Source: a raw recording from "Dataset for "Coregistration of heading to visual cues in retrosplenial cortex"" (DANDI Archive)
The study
The authors image calcium activity in posterior dysgranular retrosplenial cortex of awake, head-fixed mice in a round, air-floated chamber with visual cues on its wall, asking how this cortex aligns the sense of heading with visual landmarks. Local excitatory neurons, or axons from the anterodorsal thalamus or higher visual areas, were imaged.

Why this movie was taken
One of many recordings, not selected for its content. It shows axons from the anterodorsal thalamic nucleus in male mouse SKKS092, labelled by a GCaMP virus injected there (metadata: AAV-Syn-GCaMP6s, TITL-GCaMP6s line); stray labelled cell bodies or dendrites may show. Brightening reports calcium rises. Left: fluorescence, fixed contrast. Right: dF/F against each pixel's 25th percentile, -28% (black) to +347% (white). A motor turns wall and floor around the mouse throughout (first rotation block; lighting at each moment not given). Heading starts at 49 degrees; full turns end at 19.0, 37.9 and 56.6 s. Cue positions were not recorded. 150 frames, 0.4 s apart, 0-59.6 s, each averaging 4 raw frames (timed at 10 frames/s; the file states about 20). Pixels 1.09 µm. Sideways motion corrected; focus shifts remain and may change the whole field.

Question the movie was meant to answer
Does calcium in these axons change as heading changes, where and when, and is any change related to heading across turns?

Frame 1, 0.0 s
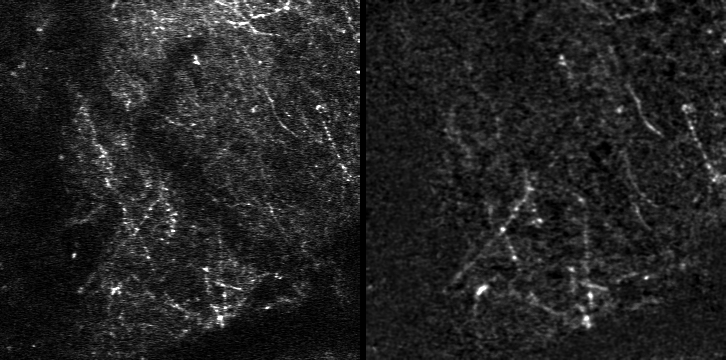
Thalamic axons from the anterodorsal nucleus branch through this patch of retrosplenial cortex as thin fibres strung with beads, probably the boutons where they release glutamate onto cortical neurons. The unlabelled dark bands between them are probably shadows of surface vessels. In other work, many neurons in this nucleus are head-direction cells, each firing most around one preferred heading. Spikes that invade the boutons open voltage-gated calcium channels, and GCaMP6s reports the calcium slowly, over a second or so. Because the head is fixed while wall and floor turn, the canals get no turning signal; any heading-linked activity must come from visual cues, floor motion or internal dynamics. The test is whether a given axon lights up at the same heading on each turn.

At a heading of 49 degrees, a subset of axons already holds calcium above its own baseline: a forked, beaded fibre in the centre of the close-up, a cluster of boutons and short segments below it, and several long fibres elsewhere. Beads along one fibre probably rise together because they share its spikes. Other beaded axons, brightly labelled in raw fluorescence, show little dF/F, so brightness there probably reflects indicator or resting calcium. One frame cannot establish tuning.

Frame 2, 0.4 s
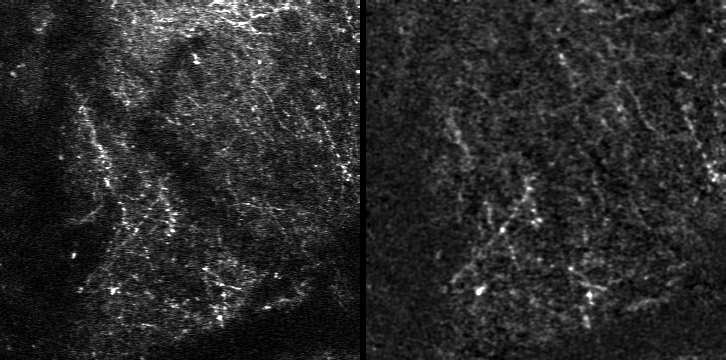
The forked axon and its neighbouring boutons keep their calcium raised. That fits either continued firing or GCaMP6s still reporting spikes from before the movie began, since 0.4 s is short for this indicator. If the turn is steady, heading has moved only about 8 degrees, so little change in a head-direction signal would be expected.

To the left of the fork, the brightly labelled beaded axon that showed little dF/F now rises modestly along a continuous stretch, as it would if spikes had invaded the whole branch. Several long fibres on the opposite side of the field fade at the same time. However, fine fibres also appear and vanish in raw fluorescence, and the thick branches at the top edge change shape, so a small focus shift probably contributes to both changes. The rise counts as a real response only if it persists or recurs with the focus stable.

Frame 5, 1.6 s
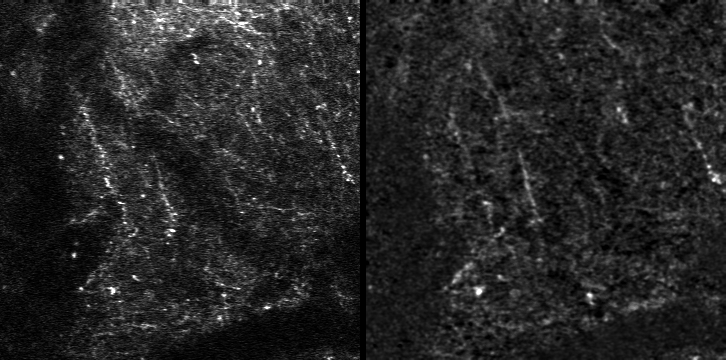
The imaged plane has probably moved through the tissue, so different stretches of thalamic axon now give the signal. The forked fibre's oblique branch fades step by step, while a straight fibre running up from the fork emerges, peaks near 1.2 s and remains. By 1.6 s another segment appears further along the same line. Spikes cross such distances within about a millisecond, so this creeping pattern is not a spike travelling along an axon. Thick branches at the top edge also lose their raw outlines, which supports a change in depth. The "fork" may therefore be two axons at different depths.

A real fall in the oblique branch's firing could contribute, since one second allows some GCaMP6s decay, and heading has moved roughly 23 degrees if the turn is steady. However, a bright bouton cluster below it stays lit, and the modest rise in the left-hand axon has not grown, so that earlier candidate response is unsupported. No heading tuning can be inferred yet.

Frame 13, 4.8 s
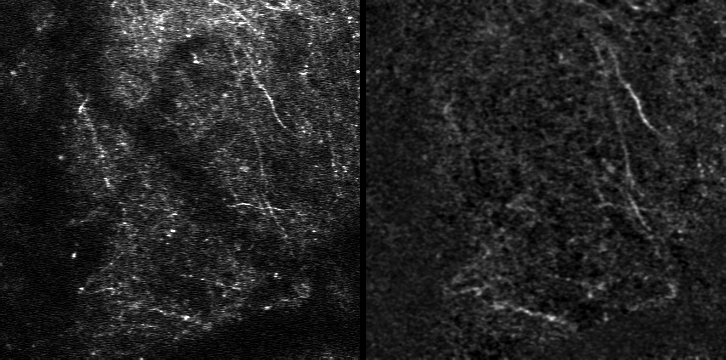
At least two long, fairly smooth axons on the side opposite the left-hand axon have probably fired, filling with calcium together. They are essentially undetectable at 3.2 s, lit along much of their length by 3.6 s and still strong at 4.8 s. A burst of spikes does this, since it invades a whole axon almost at once and GCaMP6s then holds the signal for a second or more. The tissue well away from them changes little as they appear, which favours firing over a sudden change in depth.

Slower depth drift continues, however: the left-hand axon loses its lower beads while its upper end sharpens, and another fibre emerges along the lower edge by 4.8 s. Focus could therefore still have exaggerated the rise.

Two of the long fibres lit at 0.0 s follow the same courses, so this is probably the same pair lighting again. They were already lit at the starting heading and return about 69 degrees later, after more than 2 s of darkness, so one narrow preferred heading does not fit well. A heading-locked response should recur near 22.5 and 41.5 s, provided they are in focus.

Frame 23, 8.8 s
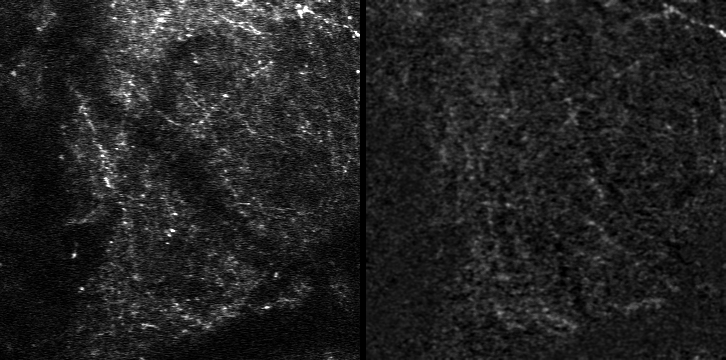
The long smooth axons drop out and a different set of thalamic fibres takes over. Those axons, strong at 4.8 s, lose about half their signal every 0.4 s and are almost gone by 5.6 s, which is fast for GCaMP6s decay. Patches below baseline also open nearby, as if fibres usually there had left the imaged plane. Loss of focus therefore probably hastened their fall, even though firing is the likelier reason for their onset.

A beaded axon running across their former path is a second candidate for firing. Its boutons appear together by 6.0 s, peak at 6.0-6.8 s and dim over the next two seconds, as GCaMP6s would after a spike burst. The lower-edge fibre first seen at 4.8 s also brightens by 6.8 s and weakens by 8.8 s. The left-hand axon and several puncta stay visible, so labelled tissue was not lost wholesale, but a bright process emerging at the upper corner suggests depth is still drifting.

The crossing axon rose roughly 110 degrees into the turn; tuning predicts recurrence near 25 and 44 s.

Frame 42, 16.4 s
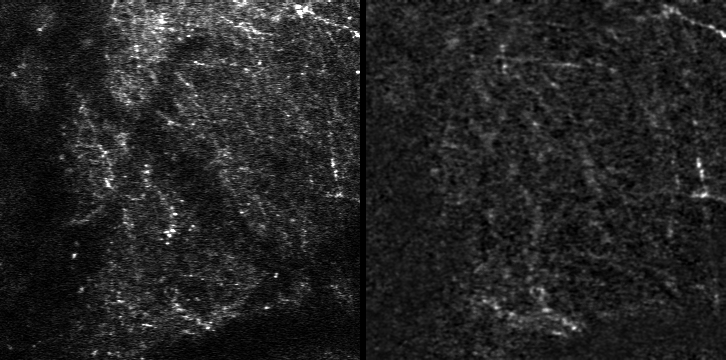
Calcium is probably rising again in a beaded thalamic axon at the lower edge, the best candidate for firing in this interval. The area is faint and diffuse at 11.2 s, a short stretch is bright by 12.8 s, and the axon is strongest near 14.4 s and still raised at 16.4 s, as GCaMP6s would be during repeated spiking. It follows the course of the lower-edge fibre lit at 6.8 s, so this is probably the same axon responding twice, about 125 and 240 degrees into one turn. Two rises over 100 degrees apart argue against one narrow preferred heading. Its lit outline also changes from frame to frame, so depth shifts still contribute. If either rise is tied to heading it should recur near 25.5 or 31.7 s.

Focus better explains the network of fibres that sharpens near the left-hand axon at 11.2 s and is mostly gone by 12.8 s, since many neighbouring processes change together. At 16.4 s a beaded segment on the far side and a thin transverse fibre have just appeared, too recently to interpret.

The upper-corner process stays bright throughout, across roughly 140 degrees, so its signal is not narrowly tied to heading here; sustained calcium or a lasting depth offset could explain it.

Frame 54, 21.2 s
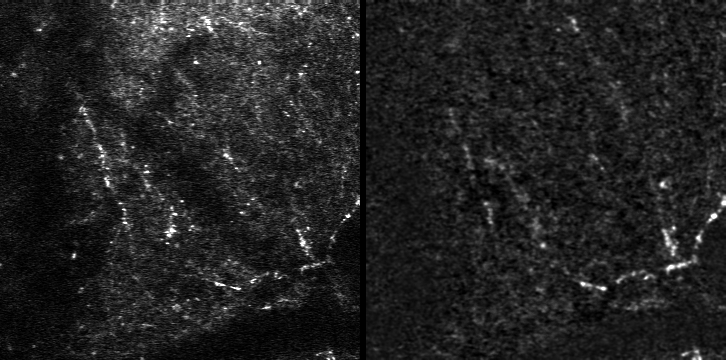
A long, beaded thalamic axon and short processes beside it near the far lower vessel shadow abruptly carry a strong signal, as if spikes had invaded the arbor and filled its boutons with calcium. They are undetectable at 20.4 s but lit along much of their length at 21.2 s. A rapid depth change is at least as likely: the left-hand axon simultaneously sharpens into a longer line and loses its side loops, and a new bright spot enters at the bottom edge. If the turn is steady, onset is about 42 degrees into the second turn, so tuning predicts recurrence near 40 s. This beaded axon cannot be assumed to be the earlier smooth pair returning.

Beforehand, the lower-edge group and far-side segment fade by 18.0 s, compatible with GCaMP6s decay. The upper-corner process also weakens, partly returns, then disappears. As heading returns to its start near 19 s, the initial strong forked pattern does not reappear. The left-hand axon does rise modestly from 18.8 s, recalling its rise at 0.4 s, but focus prevents calling this tuning.

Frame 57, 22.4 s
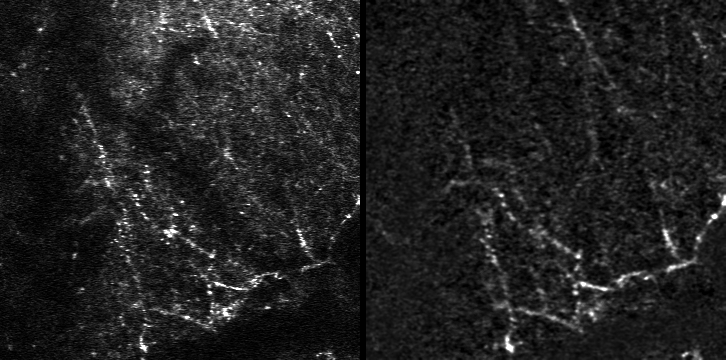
A second thalamic axon has probably fired a burst of spikes. Beads running from a hook beside the left-hand axon, past the tip of the long axon and down to the vessel shadow are dark at 21.6 s, barely visible at 22.0 s and lit at 22.4 s. Hook, middle and lower end brighten in the same 0.4 s, as they would when spikes invade one arbor almost at once and fill all its boutons with calcium.

The long axon by the vessel shadow peaks at 21.6 s and has already begun to dim, so the two rose about a second apart and probably do not share spikes. It stays on the same course for 1.2 s, which slightly strengthens the case that it too fired.

Other fibres also join: an upper smooth fibre and a transverse lower one are clear by 21.6 s, and a beaded column below the left-hand axon follows at 22.0 s. The left-hand axon loses its sharp outline over the same second, so depth drift contributes to this spread.

Heading is about 65 degrees into the second turn when the hooked axon rises; tuning predicts a return near 41 s. No such rise was seen near 3.5 s in the first turn. The upper fibre lies on a different course from the earlier smooth pair, so it is not their predicted return.

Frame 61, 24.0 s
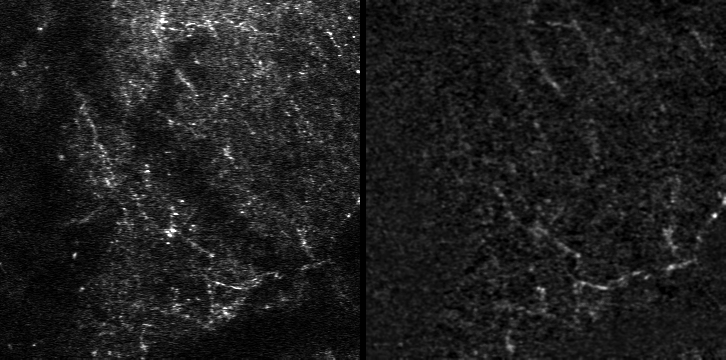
Calcium is probably being cleared from both thalamic axons that lit up near the vessel shadow. The hooked axon's boutons dim together along an unchanged path, falling to about half their 22.8 s level by 24.0 s, which suits GCaMP6s decay after a short burst. The long axon keeps its course too but fades more slowly, taking about 2 s from its 21.6 s peak to halve, as if it fired for longer or more strongly. Their different onsets and decays suggest two axons with separate activity rather than branches of one.

Focus still contributes: the beaded column and lower transverse fibre fade almost to background, while a short oblique axon emerges beside the fading upper fibre by 23.6 s. The left-hand axon remains in raw fluorescence, so the plane has not shifted wholesale.

The long axon's signal has lasted about 53 degrees, compatible with a broad heading response blurred by the slow indicator. No clear onset of the earlier smooth pair occurs at their predicted heading, which weakens their candidacy without excluding tuning.

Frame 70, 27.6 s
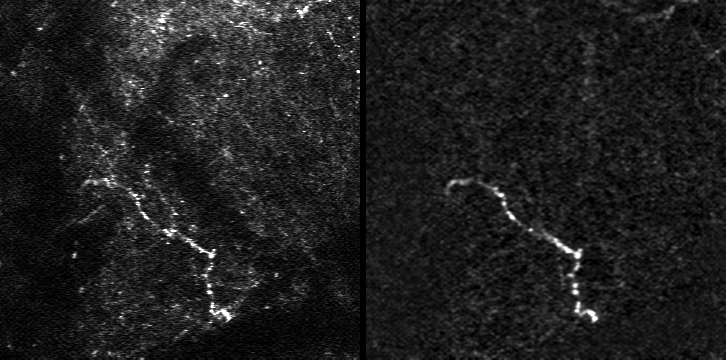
The hooked thalamic axon has probably fired a second and stronger burst, filling its boutons with calcium. Its first signal has fully faded and the field is almost quiet at 26.4 s. The beads are partly lit at 26.8 s and strong from the hook beside the left-hand axon to the vessel shadow by 27.2 s; they peak at 27.6 s at roughly twice the first burst's height. The same beads light in the same places, so this is very probably the same axon. The left-hand axon and bouton cluster persist in raw fluorescence at 27.2 s, although a process emerging at the top edge shows that depth still varies.

The long axon kept fading to near background by 26.4 s, consistent with calcium clearance. It stays dark while the hooked axon fires across its tip, which confirms that the two do not simply fire together.

This onset came about 150 degrees into the turn, some 85 degrees after the first, which does not fit one narrow preferred heading. No matching event was noted near 7.9 s in the first turn; a return is predicted near 45-46 s. The earlier crossing axon shows no clear return near 25 s.

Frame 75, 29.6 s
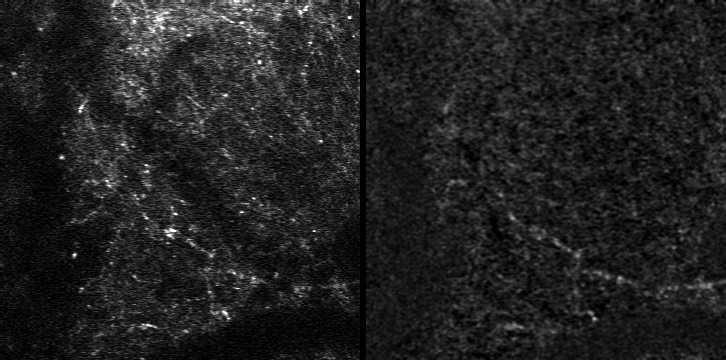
Calcium is probably being cleared from the hooked axon as its second burst ends. Its boutons stay near peak until 28.0 s, then dim together from hook to vessel shadow, halving in about 1.2 s and falling to a third of peak by 29.6 s. Because the path and bead positions hold while the signal falls, and the neighbouring bouton cluster stays bright in raw fluorescence, GCaMP6s decay fits better than loss of focus. The pace matches the decay of the first burst, and the faster rise and slower fall strengthen the case for spikes. The clear signal spans roughly 40-50 degrees, as a heading-tuned axon might give, but the first burst came at a different heading.

At 29.6 s a separate beaded thalamic fibre is clear, running from near the hooked axon's corner along the vessel shadow. It was barely visible at 29.2 s and rises while the hooked axon falls, so the two probably do not share spikes. A small depth change could also reveal it, since the left-hand axon's upper end brightens too. Onset came about 205 degrees into the turn; tuning predicts a return near 48 s.

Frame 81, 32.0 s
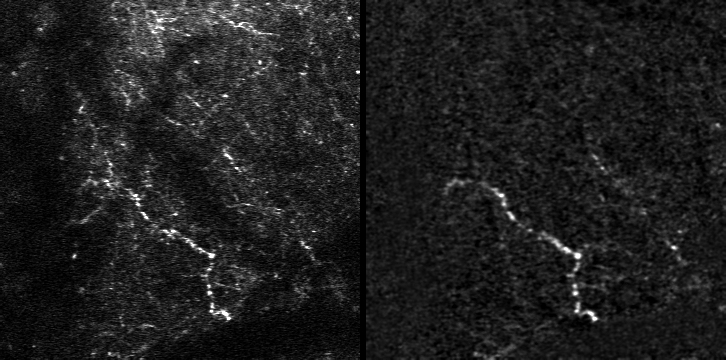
The hooked thalamic axon has probably fired a third burst, refilling its boutons with calcium. Its trace is nearly lost by 30.8 s, returns faintly along the path at 31.2 s, and is strong from hook to lower tip by 31.6 s with the same beads, so this is very probably the same axon. A lower-edge segment, lit from about 30.0 to 31.2 s, fades as the hooked axon brightens, so a small depth shift may exaggerate the jump.

The three bursts of this turn come about 65, 150 and 235 degrees into it, some 4.5 s apart, which does not fit one narrow preferred heading. A rhythm unrelated to heading, a drifting internal heading signal or focus hiding a single broad response could still explain them. No matching first-turn event was noted near 12.5 s; the next test is near 50 s.

The flat lower-edge segment lies on a different course from the oblique lower-edge axon of the first turn, so it is not that axon's predicted return. Another segment appears nearer the corner at 31.6 s.

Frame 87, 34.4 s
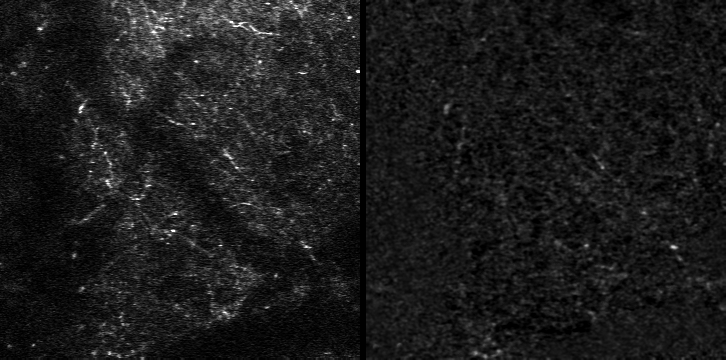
Calcium is probably being cleared from the hooked thalamic axon as its third burst ends. Its boutons dim step by step from 32.0 s along an unchanged path, halving in about 1.2 s and leaving little by 34.4 s, the same pace as after the earlier bursts. That repeated pattern favours GCaMP6s decay over loss of focus, though the left-hand axon's outline shifts and patches fall below baseline near the lower vessel shadow, so depth drift may speed the loss. This clear signal spans roughly 40 degrees.

Processes crossing the vessel shadow from near the hooked axon's corner brighten at 32.4 s, stay raised to about 33.2 s, then fade. They rise while the hooked axon falls, so they are probably not its branches. They follow the course of the fibre first clear at 29.6 s, which stayed partly lit in between, so this is probably that fibre brightening again about 255 degrees into the turn. Its signal spans more than 70 degrees and is not sharply tied to heading; returns are predicted near 48 and 51 s. The lower-edge segment stays lit, outlasting both.

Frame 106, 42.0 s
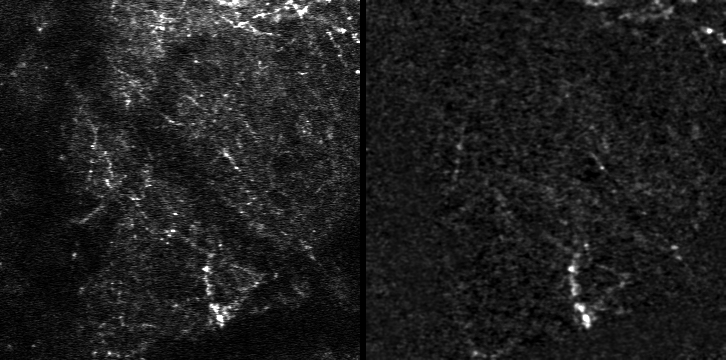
The hooked thalamic axon has probably fired a fourth time. It is dark at 39.6 s, partly lit at 40.0 s and at its peak at 40.4 s, when its boutons are lit from the hook beside the left-hand axon down to the vessel shadow. By 42.0 s only a faint trace of its upper course remains, so calcium is probably being cleared at its usual pace. This rise came about 50 degrees into the turn, near the first burst of the previous turn at about 65 degrees but far from the other two, at 150 and 235. A single preferred heading does not explain all four.

A short beaded process beside its lower end is a separate axon. It lights at 36.4 s, peaks at 37.6 s, fades by 40.0 s while dark along the hooked axon's path, and returns about as strongly at 42.0 s. Its beads match the boutons lit below the fork at 0.0 s but not those of the hooked axon. Its two onsets lie about 335 and 80 degrees into their turns, and processes at the top edge or upper corner return with it, favouring a shared depth shift over heading-linked firing. Neither the smooth pair near 41.5 s nor the long axon near 40 s makes a return.

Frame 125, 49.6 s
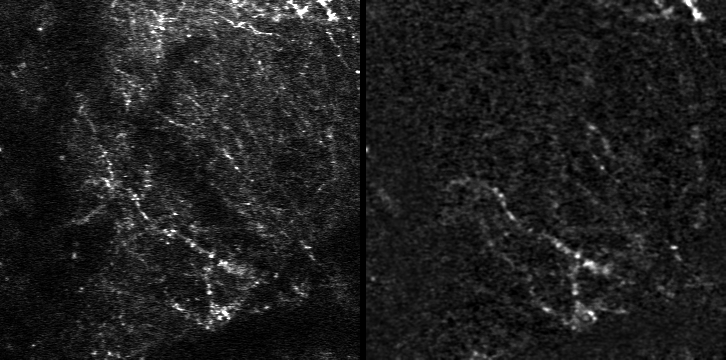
The hooked thalamic axon has probably fired a fifth time: its beads are dark at 48.0 s, faint at 48.4 s, lit from the hook to the lower vessel shadow at 48.8 s and already dimming by 49.6 s. Onset is about 210 degrees into this turn, near its burst at about 235 degrees last turn.

Together with the rises at 65 and 50 degrees, this gives two headings, roughly half a turn apart, that each recur once, a hint of heading-linked activity. The axon stays dark at 45.6 s, however, when its strongest burst, at 150 degrees, should have recurred, so one narrow preferred heading remains unlikely. Upper-corner processes brighten at 48.8 s, in the same step, so depth shifts, perhaps themselves recurring with rotation, could contribute.

A beaded fibre crossing the hooked axon's corner is lit from 47.6 s and fades by 48.4 s, but its course differs from the 29.6 s fibre, whose predicted return is not seen.

Earlier, the short beaded process is nearly gone by 45.2 s and flickers back at 46.0 s. A curved fibre appears at 44.0-44.4 s on a different course from the crossing axon, which does not return; a long oblique axon joins it at 45.2 s, and both fade by 47.2 s.

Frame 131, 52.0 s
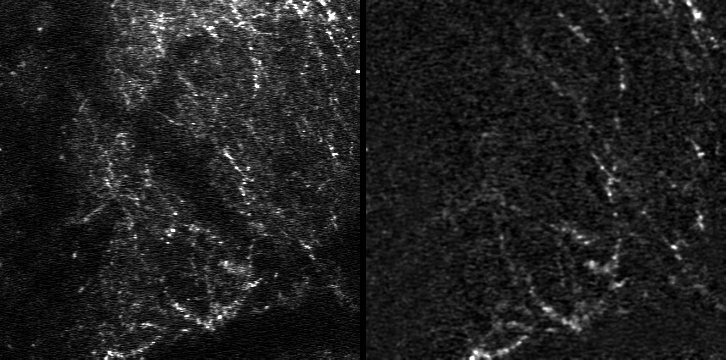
Calcium is probably being cleared from the hooked thalamic axon after its fifth burst. Hook, middle beads and lower column dim together in place, halving in about 1.2 s as after earlier bursts, until little of the path remains by 51.6 s. That shared, repeated pace fits GCaMP6s decay. Boutons along the lower vessel shadow instead brighten until 50.4 s, when a second arm joins them, so they probably belong largely to another axon. An oblique axon beyond them is raised from 50.0 s for about 2 s.

Fibres at the lower edge and toward the near corner brighten from 50.8 s and are strong by 52.0 s. These are not the fibres that lit there before: in the first turn it was an oblique beaded axon, in the second a flat short segment, and now a chain below the vessel shadow and a fibre entering from the corner. The coincidence of rises near 240 degrees in three turns therefore comes from different fibres and does not show heading tuning of any one axon.

At 52.0 s, separate beaded fibres across the field appear together, among them a long straight axon. This favours another depth change, though shared firing is possible.

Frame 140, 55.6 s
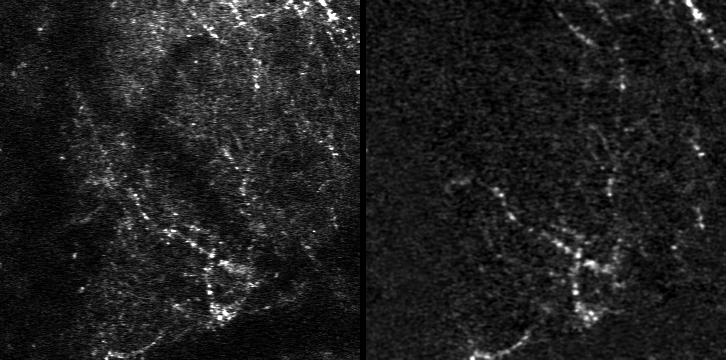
The hooked thalamic axon has probably fired a sixth burst. Hook, upper path and lower column are all partly lit at 55.2 s and reach their peak by 55.6-56.0 s. An upper straight axon, upper-corner processes and far-side segments strengthen in the same step, so a depth shift may exaggerate the jump. Even so, the bead positions are those of the earlier bursts and their near-simultaneous rise fits spikes invading one arbor.

The beads beside its lower column, lit from 52.8 s, match the short beaded process of 36-44 s, so that earlier signal belongs to a separate axon and not to an early part of this burst. This burst comes about 335 degrees into the turn, where none was seen in the two earlier turns, further weakening single-heading tuning.

The lower-edge fibres dim, recover, weaken by 55.2 s and partly return, so their signal spans roughly 90 degrees and is broad or distorted by focus. Boutons at the lower vessel shadow stay bright from 52.8 s, compatible with repeated firing or a lasting depth offset.

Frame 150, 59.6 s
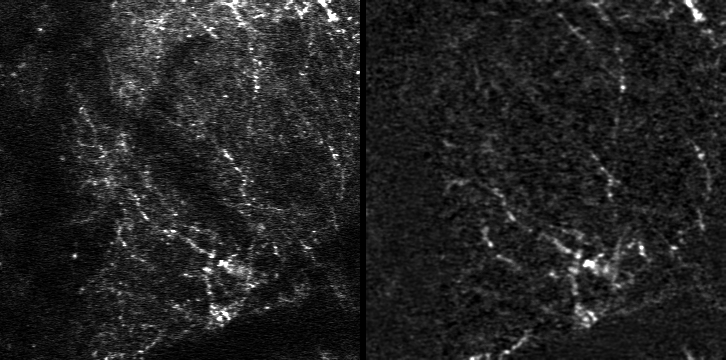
The hooked thalamic axon clears most of its calcium by 57.6 s, then probably fires a seventh time: its beads are lit by 58.4 s, peak at 58.8 s and are already dimming at 59.6 s. Nearby lit fibres, including the straight beaded axon and the lower-edge group, keep their outlines as it rises, so firing explains this onset better than a depth jump. A second strand beside its upper course was already lit while the hooked axon was dark, so it is another axon. This rise comes about 35 degrees into the fourth turn, near the bursts at 65 and 50 degrees in the two turns before. Bursts at other headings between them still rule out one narrow preferred heading.

The straight beaded axon, first seen at 52.0 s, brightens sharply at 57.2 s and crosses an oblique fibre already lit at 56.4 s. The curved fibre of 45 s also returns at 57.2 s, at a heading more than 120 degrees away from its first appearance, so it shows no heading link.

By 59.6 s the straight axon's lower half vanishes as other processes appear, favouring a depth shift. Calcium very probably changes in these axons, but heading tuning remains unproven.

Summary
Anterodorsal thalamic axons bring head-direction signals to retrosplenial cortex. Spikes open calcium channels in their boutons, and GCaMP6s reports that calcium over a second or so. With the head fixed, heading information must come from cues, floor motion or internal dynamics.

From 0 to 21 s, different fibres brighten and fade, often as neighbouring processes also change, so focus shifts confound many events. A smooth pair, lit at 0.0 s and again at 3.6 s, is the best early candidate for firing. A long axon lights at 21.2 s and dims in place until 26.4 s. The clearest activity is in a hooked, beaded axon. All of its visible length fills with calcium within about 0.4-0.8 s and clears along the same path, halving in about 1.2 s. It does this seven times, peaking near 22.8, 28.0, 32.0, 40.4, 49.2, 55.6 and 58.8 s. Fast rise, slower fall and unchanged beads fit spike bursts. Activity at the lower edge and vessel shadow becomes prolonged after about 50 s.

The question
Partly. Calcium very probably changes in some axons during rotation, best shown by the hooked axon. A consistent relation to heading is not shown.

The wall turns steadily, about 19 degrees per second. The hooked axon's bursts begin about 65, 150 and 235 degrees into turn two, 50, 210 and 335 into turn three, and 35 into turn four; none was seen in turn one. One narrow preferred heading does not fit. Bursts near 65, 50 and 35 degrees in successive turns, with others about half a turn away at 235 and 210, hint at a repeating pattern, but seven onsets do not cluster by heading, or by half-turn, beyond chance.

In another recording of the same field in this mouse, the same axon bursts about 145, 310, 355 and 55 degrees into its first two turns, then is dark for the last 34 s, nearly two turns. That also speaks against fixed tuning, though focus could hide it. The rises near 240 degrees at the lower edge come from different fibres in each turn and are not evidence of tuning.

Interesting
First, neighbouring axons are active at different times: the long axon rises a second before the hooked one, then stays dark through the hooked axon's later bursts. One cortical patch probably receives distinct thalamic signals. Confidence is moderate; volumetric imaging with sparse labelling would separate their arbors.

Second, a short beaded process beside the hooked axon's lower end lights with one bead pattern at 0.0, 36.4-39, 42-44 and 52.8-55 s, often while the hooked axon's upper path is dark. It is very probably a separate axon rather than a branch with its own calcium. Depth shifts may explain part of its recurrence; a calcium-independent red label would settle this.

Third, the hooked axon bursts repeatedly only after 22 s, and only from 7 to 25 s in the other recording. Arousal, locomotion, lighting or a drifting internal heading signal might gate it, or it may have been out of focus when dark; its resting signal is too faint to tell. In rats rotated until disoriented, anterodorsal head-direction cells keep firing but lose direction specificity [PMC9770022]; something similar here is a guess. Pupil and movement records, a red structural channel and many light and dark turns, with heading decoded from simultaneously recorded thalamic neurons, could distinguish these.

